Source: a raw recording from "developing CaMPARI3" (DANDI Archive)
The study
CaMPARI is a fluorescent calcium sensor that violet light converts permanently from green to red while calcium is high. It also dims reversibly on binding calcium (opposite sign to GCaMP). To develop CaMPARI3, CaMPARI1 and candidate variants were expressed in mice with viral vectors and compared by two-photon imaging of living visual cortex.

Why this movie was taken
It is one of many recordings comparing variants; nobody chose it for what it shows, and it may be uneventful. Mouse phpV14-1 (60 days old) expresses CaMPARI1 variant 14 after retro-orbital injection of a PHP.N-capsid virus. Visual cortex, 90 µm deep by the recording's name, 950 nm, during visual stimulation (type and timing not stored). Left: fluorescence, fixed contrast; active neurons should darken. Right: same area, fall below each pixel's 85th percentile in the clip, in noise units, 1 (black) to 10 (white); a calcium rise would light up. 150 frames, 0-59.6 s, 0.4 s apart, each averaging 12 raw frames; smoothed in space and time. Cropped to 172x172 of 512x512 px; crop and excerpt placed using the authors' traces, not at random. Scale not recorded. Motion and bleaching uncorrected. Flickering mottle is noise; movement, bleaching, stray light or vessel shadows can also show.

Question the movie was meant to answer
Does fluorescence change locally during the recording, and if so where, when and for how long?

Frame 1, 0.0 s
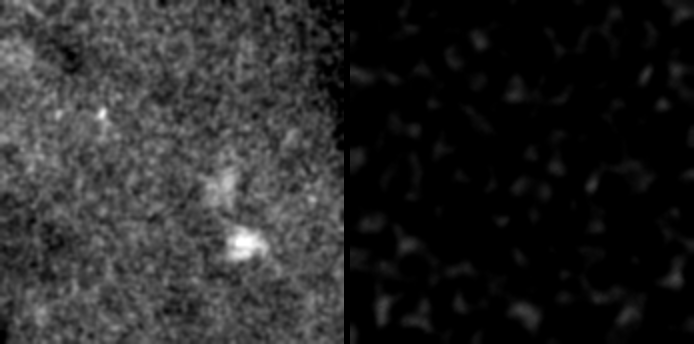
Sparsely labelled neurons and the surrounding mesh of dendrites and axons lie in the superficial visual cortex of a living mouse. At 90 µm this is probably layer 1 or its border with layer 2, where cell bodies are few and apical dendrites receive long-range and local input. When a neuron fires, voltage-gated channels admit calcium, which pumps and buffers clear over hundreds of milliseconds to seconds. In CaMPARI, calcium-bound calmodulin grips its partner peptide and shifts the fluorescent protein toward a dimmer state, so activity should appear as a reversible darkening. The recording tests whether variant 14 reports visually driven calcium this way.

Two neighbouring structures hold much more sensor than the faint neuropil: a compact bright one, probably a soma, and a dimmer one beside it that may be a second cell partly out of focus. Both are almost blank in the map of fluorescence loss, so they sit near their own upper fluorescence level, consistent with low resting calcium. The weak patches elsewhere are scattered and match no cell outline, as expected of noise. One frame cannot show whether these cells respond, and the dark corner opposite may be a vessel shadow or poorly labelled tissue.

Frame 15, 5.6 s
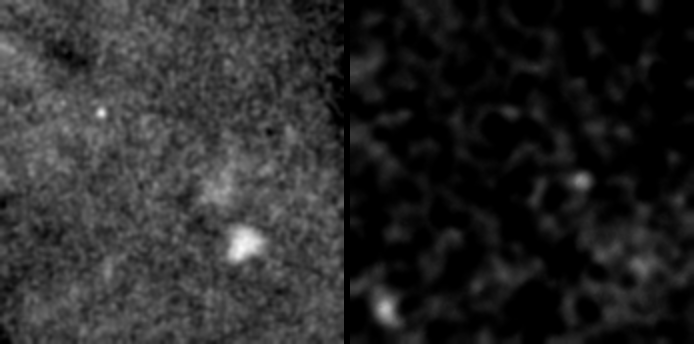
The neuropil mesh brightens slightly and then dims. The fluorescence-loss map is nearly empty at 3.6 s, but by 5.6 s a weak loss, about 4% of the neuropil's brightness, spreads over much of the field. The bright soma does not escape it: it falls by about 4% from 4.4 to 5.6 s. Synchronous calcium entry into many axons and dendrites could darken the sensor this way. A small shift in depth, from breathing or pulse, would do the same by moving structures out of focus together.

The best local candidate is a faint patch in the neuropil at the lower left, perhaps an out-of-focus cell. It is dim from about 0.8 to 2.8 s, recovers by 3.6 s and fades again by 5.6 s. That reversibility fits repeated calcium rises, but also tissue rocking through the focal plane.

The paler cell also fades, by roughly 9% between 4.0 and 5.6 s and mainly along one edge, so movement is the likelier cause there. The bright soma's brief loss near 1.6-2.0 s, about 4%, sat over the middle of its body while the neuropil was quiet. A small calcium rise is possible, but the loss is too weak to tell from a change in focus.

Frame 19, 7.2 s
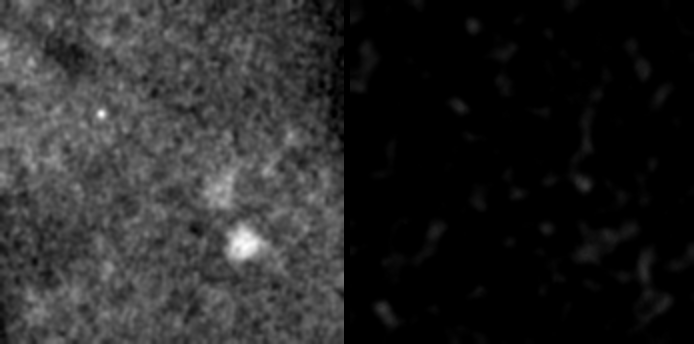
The widespread dimming reverses: the neuropil stays dim at 6.0 s, mostly recovers by 6.8 s and has almost no loss left at 7.2 s. The lower-left patch is strong until 6.0 s and fades over the same second. This timing suits calcium being pumped out and the sensor returning to its bright state, but unrelated structures recovering together point at least as well to tissue settling back into focus. That weakens the patch as a local responder.

The paler cell lost signal mostly around its upper rim while part of its interior stayed bright, and the rim refills by 7.2 s. This still looks more like displacement than a rise in somatic calcium.

The bright soma joins this dimming and recovers slightly later. Its loss covers the whole body evenly at 5.6-6.4 s, reaches about 6% at 6.4 s and has largely gone by 7.2 s. A small calcium rise is possible, but it began with the field-wide dimming, so a shared change in focal depth explains it more simply.

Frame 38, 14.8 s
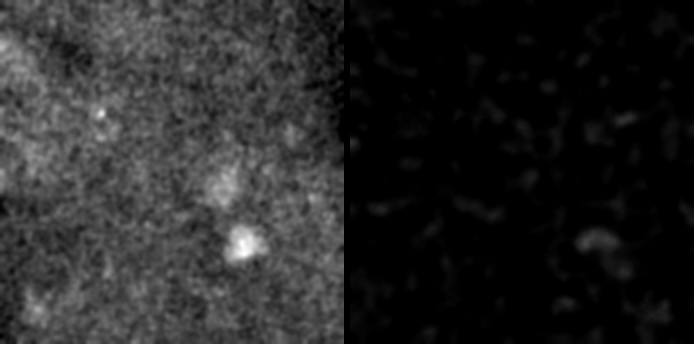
The bright soma now gives the clearest local candidate for a calcium rise. Its loss covers much of the body at 8.4 s and is deepest at 8.8-9.2 s, when its excess brightness over the surroundings is down by about 17%, while the neuropil stays nearly quiet. By 9.6 s the loss looks like a ring around a spared centre, and it is largely gone by 10.4-11.2 s. Calcium entering during a short burst, then being pumped out over a second or two, would dim and restore the sensor like this. The ring could mean that the cytoplasm recovers last, but a rim is also what a shift in depth leaves, and the soma's outline becomes more triangular at 8.4 s. Firing is therefore plausible, not shown.

The neuropil dims broadly again at 11.6-12.4 s. The lower-left patch fades strongly with it, and both cells lose some signal; most of this has recovered by 13.6 s. This repeats the coupling seen near 5.6 s, favouring tissue movement or brain-wide input over a local response.

At 14.8 s the soma loses signal again, rather more along its upper side, which fits displacement better. The paler cell shows no response of its own.

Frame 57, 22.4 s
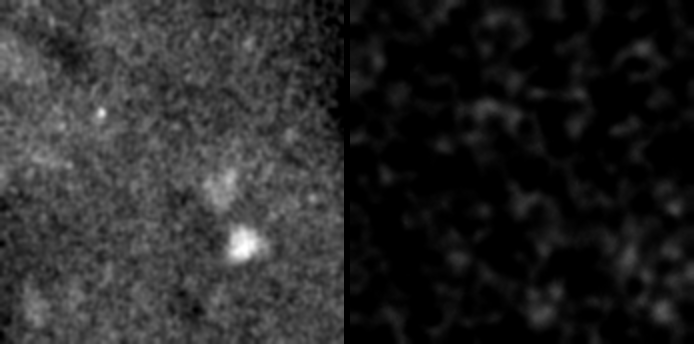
The bright soma returns to its high-fluorescence state: the loss along its upper side shrinks to a small spot by 16.0 s and is gone by 17.2 s. Falling calcium would restore the sensor this way, but the loss stayed on one side throughout, so displacement remains likelier. A weaker, elongated loss crosses the soma at 18.4 s as its outline becomes more triangular, then fades by 21.2-22.4 s. That again ties its dimming to a change in the imaged section, leaving firing unproven.

The neuropil is near its brightest at 16.0-17.2 s, then dims patchily from 18.4 s and most broadly at 22.4 s, while the bright soma is spared. Shared synaptic input could raise calcium in fine processes without making this cell fire, but slight defocus or slow bleaching would also do it. The lower-left patch dims weakly at 18.4-20.0 s yet is nearly spared at 22.4 s, so its coupling to the neuropil is looser than I suggested. The paler cell shows no loss filling its body.

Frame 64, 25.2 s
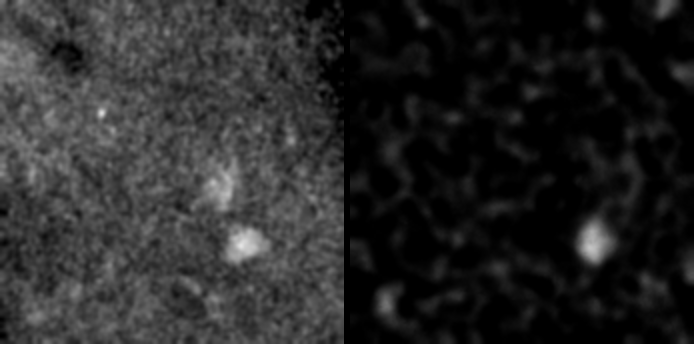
The bright soma now dims more strongly than at any earlier moment, and the loss fills most of its body instead of only one edge. It is spared until about 23.2 s, loses signal weakly from 24.0 s, then darkens steadily, so that by 25.2 s about a quarter of its excess brightness over the surroundings is gone. The neuropil carries only a weak, steady mesh of loss and shows nothing comparable. Calcium building up over repeated spikes would drive more and more sensor into its dim state in this way, and this is the best candidate so far for a somatic response.

The soma keeps its place and width while it fades, which argues against its sliding out of the imaged section; one side dims less, so its lobe on that side stands out. Some tissue does change, however. The dark, probably vascular spot at the upper left sharpens, a curved process appears below the soma by 25.2 s, and the lower-left patch loses signal too. A slow shift in depth could therefore add to the dimming. The paler cell shows no body-filling loss. Recovery of the soma without the earlier section returning would favour calcium.

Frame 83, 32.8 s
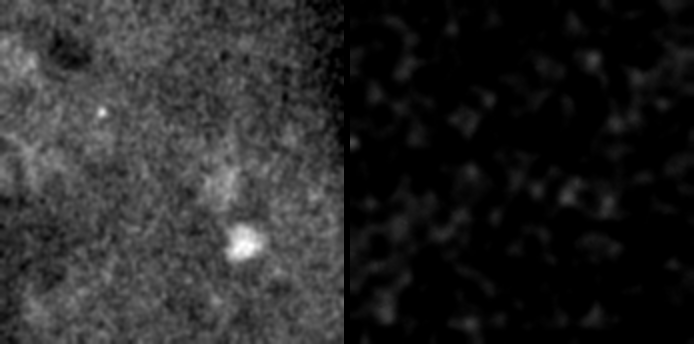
The bright soma probably completes a calcium transient here, the clearest local response so far. Its loss peaks near 26.0 s, reaching the top of the scale in the middle of the body, when about 14% of its raw fluorescence and nearly 40% of its excess over the surroundings have gone. A run of spikes would load the cytoplasm with calcium over about two seconds; pumps and buffers, plus calcium's release from the sensor, would then restore fluorescence more slowly. Recovery is about a third complete at 27.6 s, half complete at 28.4 s and nearly 90% complete at 30.0-30.4 s.

The soma keeps its position and width throughout, and the curved process below it fades before the loss peaks, so a depth shift alone is a poor explanation. In other two-photon recordings, cell bodies change little when displaced by a few micrometres (PMC7318612). Movement may still contribute: the neuropil dims by about 1% near 25.6 s and again at 28.8 s, and the lower-left patch with it, but the soma's loss is far larger and does not follow that double dip.

The soma then dims a second time, more weakly. A body-wide loss builds from 30.8 s, is deepest at 32.0 s at about 13% of its excess, and has largely gone by 32.8 s. The paler cell and neuropil dim slightly with it, so a small second calcium rise and movement are both possible.

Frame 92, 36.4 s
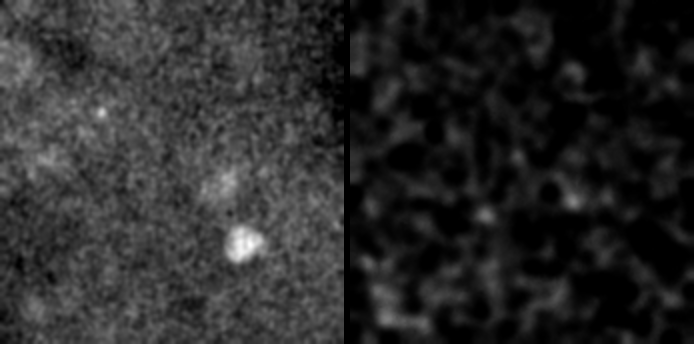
The bright soma brightens beyond any earlier level, then joins a broad dimming. From 32.8 to 34.4 s it gains about 6%, with its position unchanged, while the neuropil also returns to its bright, presumably low-calcium state. Falling calcium could restore the sensor, but a soma rising above its earlier resting level suggests that more of it has moved into focus.

Weak patches of loss reappear in the neuropil at 35.2 s and merge into a broad mesh by 36.0-36.4 s. Shared input to many axons and dendrites could raise their calcium together, but a small shift in depth would also dim unrelated processes within about a second. The soma fades by about 7% from 34.4 to 36.4 s along with them; the map shows little loss there only because the soma starts from an unusually bright level. This shared timing gives no sign of a separate second transient. The lower-left patch fades more than its surroundings, again along with the neuropil, so it is still not an independent responder.

The paler cell loses signal from a faint crescent at its lower edge at 33.6 s to most of its body by 36.4 s, strongest low in the cell. Calcium could do this, but the cell fades with the tissue around it, so displacement remains likelier.

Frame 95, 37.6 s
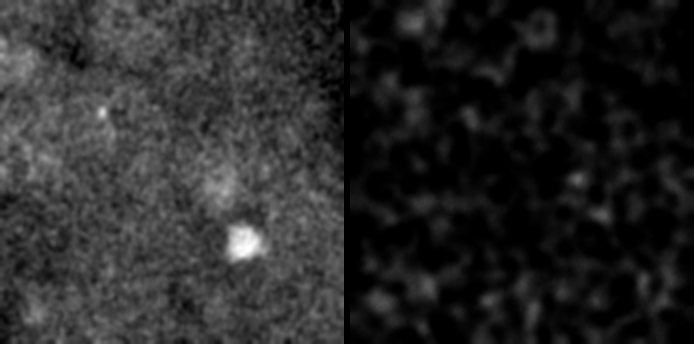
The neuropil begins to return toward its bright state but does not reach it: the broad mesh of loss is fullest at 36.8 s, and at 37.6 s it has thinned but still covers much of the field. Calcium clearance could work at this speed. As the neuropil brightens, though, the dark, probably vascular spot at the upper left sharpens and a faint process appears below the small bright point, so a slight return in depth is the likelier explanation. The lower-left patch recovers with the neuropil but keeps some loss, again without clear independence.

The paler cell's loss is strongest toward its lower edge at 36.8 s, with a haze over the rest of the body. It then splits, and by 37.6 s two weak spots remain, one near the centre and one at the side toward the bright soma. Somatic calcium should fall across the whole body, so this shifting pattern still favours displacement, with a small transient possible. The cell has regained only a small part of the brightness it lost.

The bright soma brightens by about 5% over this second, with no sign of another response.

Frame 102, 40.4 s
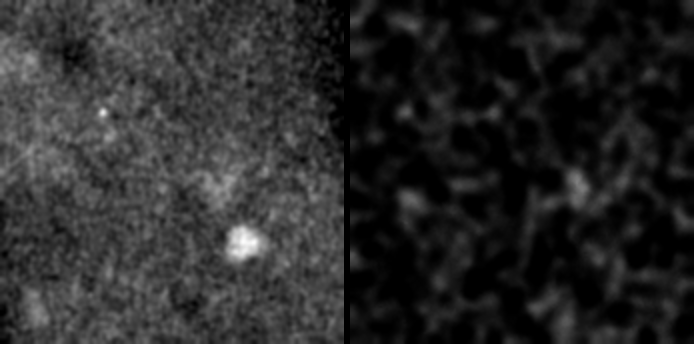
The paler cell dims further, its strongest local loss so far. The loss eases only partly by 38.4 s, grows from 39.2 s and builds into a compact patch by 40.0 s, while the bright soma shows only a weak loss low in its body. The neuropil is only weakly dim and steady when this begins, so the change starts locally. Calcium entry over about a second could dim the sensor this way.

However, the loss covers mainly the centre and the side toward the bright soma, and the cell's rounded glow becomes a ragged V. Elsewhere, the lower-left patch becomes longer without losing signal, the probable vascular spot blurs, and a thin process appears near the opposite edge by 40.4 s. These changes suggest that the imaged section has shifted again, so defocus of an already shallowly sampled cell is at least as likely. Since the cell never regained its 34 s brightness before fading again, this is also not a rise from a clean resting level.

By 40.4 s the neuropil dims in a broad mesh and the paler cell's loss narrows slightly. Whether the cell regains both its rounded form and its brightness will help separate the two.

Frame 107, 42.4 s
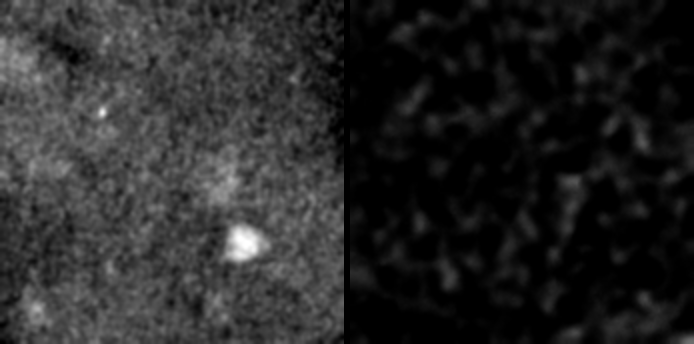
The paler cell recovers only part of its brightness. Its compact loss shrinks from 40.8 s to a smaller central region by 41.6 s, and the ragged V fills out into a broader glow by 42.0-42.4 s, but the cell regains only about a third of what it has lost since 34 s. Calcium clearance could restore the signal in about a second, but would not by itself reshape the cell or leave it dim, so a lasting change in the imaged section looks likelier than a somatic calcium rise.

The rest of the tissue shifts with it: the neuropil's mesh of loss thins steadily without clearing, the probable vascular spot sharpens and lengthens, and the lower-left patch becomes more compact and brighter. The bright soma turns triangular again and brightens by about 4%, so its outline can change without the dimming seen near 26 s.

A weak streak of loss remains from the paler cell down beside the bright soma. A dendrite holding calcium is possible, but no matching process is visible, so this is probably residual displacement or noise.

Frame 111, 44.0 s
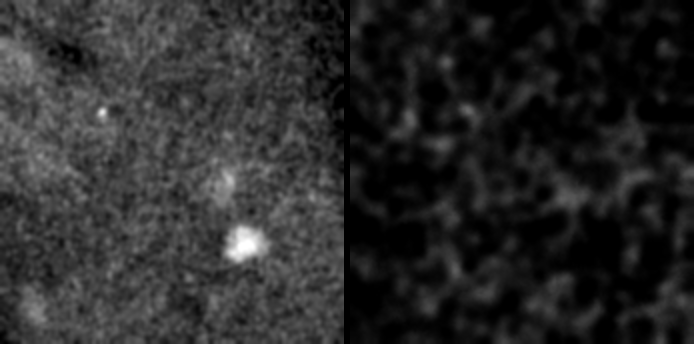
The neuropil starts another broad dimming. It carries only weak, scattered loss at 42.8 s, but patches join into a mesh by 43.6 s and spread across most of the field at 44.0 s. The two previous dimmings were deepest near 36.8 and 40.6 s, so these are roughly 4 s apart. Repeated visual input to many axons and dendrites could pace calcium this way, but so could slow vascular or brain movement, and the stimulus timing is unknown.

The bright soma loses almost no signal, although its outline turns from triangular to lobed. It shows no second transient, and shape change alone does not dim it.

The paler cell, which has stayed dim, loses slightly more signal in its lower half from 42.8 to 43.2 s, before the mesh absorbs that patch. Its upper part narrows to a bright spot instead of dimming, so displacement still fits better than somatic calcium. The streak leading down beside the bright soma shortens and largely disappears, which weakens the dendrite idea. The lower-left patch becomes more diffuse with little loss.

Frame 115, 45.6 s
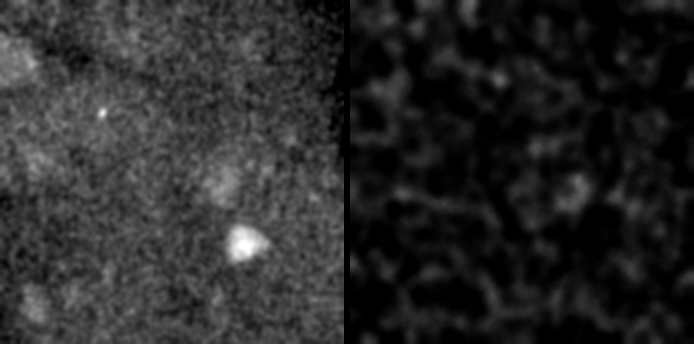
The broad neuropil dimming persists rather than clearing: the mesh rearranges from moment to moment, but as much of the field shows loss at 45.6 s as at 44.0 s. A calcium rise that cleared normally should have faded within this time. The tissue again changes section: the probable vessel lengthens into a dark band, and a rounded structure beside it, perhaps another soma, gains a sharp edge by 45.6 s. Slow brain or vascular movement therefore remains the likelier cause of these dimmings, perhaps with slight bleaching or defocus beneath them.

The paler cell stays dim, and by 45.6 s its loss looks like a small ring around a spared centre. Calcium in a thin shell of cytoplasm could look like this, but the cell's bright spot is spreading into a broader, rounder glow, as defocus would produce.

The bright soma turns triangular once more with no loss, so it is not responding. A faint line of loss crosses the neuropil at 45.2-45.6 s, but no visible process matches it, so a dendritic signal is only a guess.

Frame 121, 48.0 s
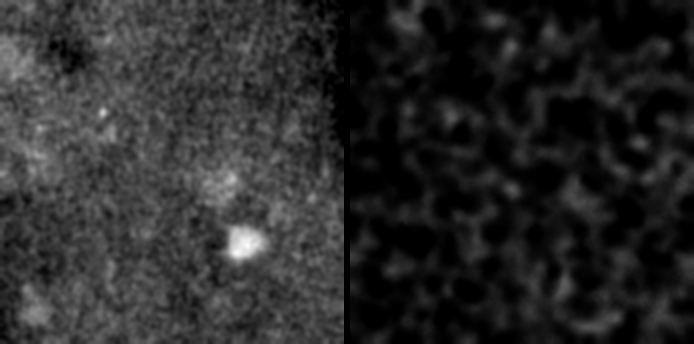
The paler cell remains dim, as it has since about 36 s, and only the pattern of its loss changes. The ring fills in by 46.4 s, becomes a compact wedge over the cell's centre and lower side by 46.8-47.2 s and weakens at 48.0 s, but the cell's brightness moves by only about 2%. A small calcium rise and clearance could lie within this, yet a loss already lasting more than ten seconds is better explained by a changed section. The filling also weakens my idea of a thin cytoplasmic shell.

The neuropil keeps a weak mesh of loss about as widespread as at 44 s. The tissue changes section meanwhile: the probable vessel shortens to a compact spot, the rounded structure beside it loses its sharp edge and the small bright point dims. The paler cell is ragged again by 48.0 s, which also fits displacement.

The bright soma rounds and then turns triangular while fading by only about 2%, far less than near 26 s. A weak streak beside it returns at 47.2-47.6 s and breaks up, still without a visible dendrite.

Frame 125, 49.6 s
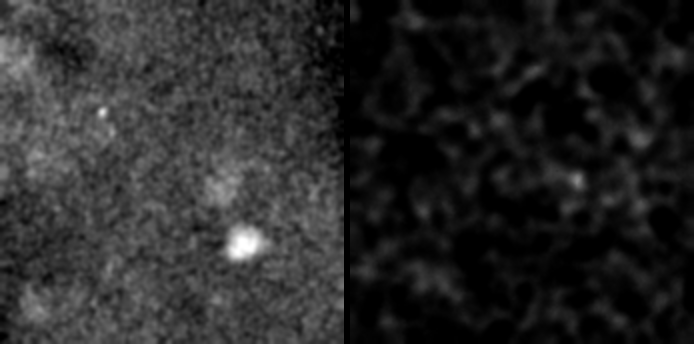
The paler cell stays dim and fades slightly further, by about 2% from 48.0 to 49.2 s, so its slight brightening by 48.0 s did not last. Loss spreads weakly over nearly all of its body by 48.8 s and remains there through 49.2-49.6 s, strongest in a small spot on its upper side. Calcium elevated in the whole cell with a local peak is conceivable. More likely, the imaged section has shifted: at 48.0 s the cell was brightest on this same side, and by 49.6 s its glow is centred lower and on the opposite side.

The neuropil's weak mesh of loss thins slightly by 49.6 s, a mild return toward its bright state. The probable vessel lengthens as this happens, as in earlier recoveries, which again favours slow tissue movement.

The bright soma rounds up and brightens a little, so it shows no second response. The streak near it disappears, and a dendritic signal there remains unsupported.

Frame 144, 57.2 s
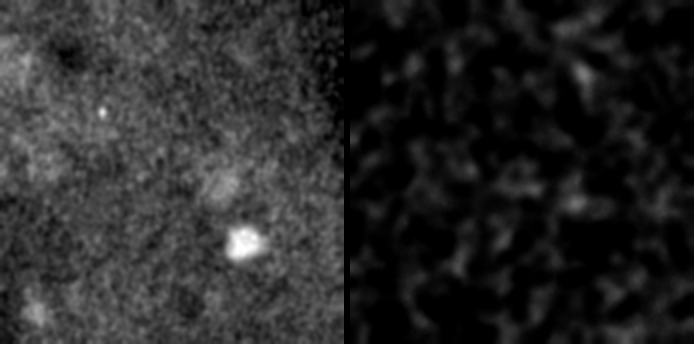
The bright soma slowly brightens, gaining about 3-4% from 49.6 s to a maximum near 54.8 s, with almost no loss throughout. Lower calcium could contribute, but the neighbouring paler cell stays below its earlier brightness, so a slow drift that brings one cell into focus and takes the other out is likelier. The strong dimming near 26 s remains the soma's only likely calcium transient.

The neuropil's weak loss comes and goes. It is least near 55 s, but covers about half the field near 53 and 57 s, as it did at 40 s, although the brightness swings are now only about 1%. The spacing is still roughly 4 s here, but with swings this small the rhythm remains uncertain. The neuropil is only 2-3% dimmer than at the start, which argues that bleaching is slight.

The paler cell keeps its loss: over nearly the whole body at 50.8 and 53.6 s, weakest near 54.8 s, then stronger toward its lower edge by 57.2 s. Somatic calcium should not stay raised for twenty seconds while its pattern drifts like this, so displacement, with noise on top, is likelier. The isolated spot of loss in the neuropil at 57.2 s matches no visible process and is probably noise.

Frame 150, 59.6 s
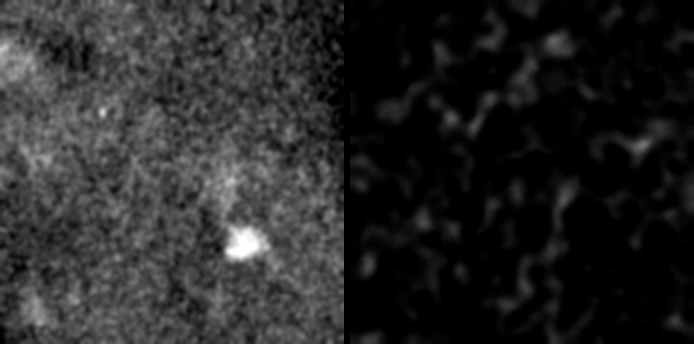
The bright soma ends the recording at its brightest, presumably with low calcium, and shows no loss although its outline turns lobed. The paler cell does not return to its early brightness: the spot at its lower edge fades from 57.6 s and is gone by 58.8 s, but a weak loss remains, and the cell changes from a rounded glow to a ragged strip reaching toward the bright soma. The small bright point dims and the lower-left patch spreads out, so the imaged section has probably shifted again.

The neuropil loss shrinks from 58.8 s to the end. Thin streaks then appear, one again passing beside the bright soma, and a small forked spot strengthens beyond the paler cell. Dendritic calcium is possible, but no visible process matches either, and time smoothing may have fewer frames to average at the clip's end, so noise is likelier.

Overall, the only probable local response remains the bright soma's, dimming from about 24 s, peaking near 26.0 s and almost recovered by 30.4 s, followed by a weaker dip near 32 s. With no stimulus times, neither can be called visually driven.

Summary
Neurons in superficial visual cortex express CaMPARI1 variant 14, which dims reversibly when calcium-bound calmodulin engages its partner peptide. Spiking should therefore darken a soma until pumps and buffers clear the calcium. One bright soma, a paler probable cell beside it and a faint neuropil mesh carry the sensor.

The bright soma showed weak, ambiguous losses near 6.4, 9.2, 15.2 and 18.4 s, then a much stronger loss across its body from about 24 s. This peaked near 26.0 s, when nearly 40% of its excess over the surroundings was gone, was half recovered by 28.4 s and almost gone by 30.4 s, probably a calcium transient. A weaker body-wide dip followed at 30.8-32.8 s. The soma then brightened above its earlier level and stayed there.

The paler cell dimmed from about 35 s and never regained its early brightness; its shifting pattern of loss favours displacement. As one cell brightened while its neighbour dimmed, the imaged depth probably drifted slowly. The neuropil dimmed broadly near 6, 12, 22-23, 25.6, 28.8, 36.8, 40.6 and 44 s, several times as the imaged section changed, and ended 2-3% dimmer, so bleaching was slight.

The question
Partly. Fluorescence does fall locally: the bright soma dims from about 24 s, peaks near 26.0 s and recovers by about 30.4 s, losing about 14% of its raw fluorescence while the neuropil loses about 1% and the paler cell little. It keeps its position and width, so calcium is likelier than movement alone, and cell bodies are known to change little with shifts of a few micrometres (PMC7318612). Visually evoked dips of about 10% are typical of CaMPARI1 in this cortex (PMC9871923), so the size is plausible. In another recording from this mouse, 70 µm deep, two somata dimmed together with the whole field, as movement or bleaching would produce; here the soma's large loss stood apart. But some tissue was shifting as it began, and a loss this large happened only once. The smaller dips at 9.2 and 32 s are possible calcium rises. The paler cell's losses and the broad neuropil dimmings are not convincing calcium signals. Without stimulus times, nothing can be called visually driven.

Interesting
1. The bright soma dimmed for about two seconds, then recovered over about four. This could reflect a sustained burst, slow calcium release from the sensor, or both; CaMPARI1's slow calcium unbinding is a known shortcoming (PMC6202339), though variant 14 may differ. I am moderately confident in the event, not its cause; simultaneous electrical recording or a spectrally separate calcium sensor would test it.

2. The neuropil dimmed about every 4 s between 36 and 44 s, but at irregular intervals earlier and only faintly later, while a probable vessel often changed shape. Vasomotion or brain movement is my first guess, shared synaptic input my second. Confidence is low. In a related CaMPARI study, gratings lasted 4 s with gaps of 4 or 8 s (PMC9871923), which would pace input more slowly than this if used here. A calcium-insensitive reference protein, a labelled vessel and respiration recording would separate these.

3. The bright soma holds far more sensor than its neighbour and shows no obvious dark nucleus. It may express more virus, carry sensor in its nucleus, or be sectioned above the nucleus; high expression could also buffer calcium and slow its transient. This is speculative. A depth stack with a nuclear label and different viral doses would test it.

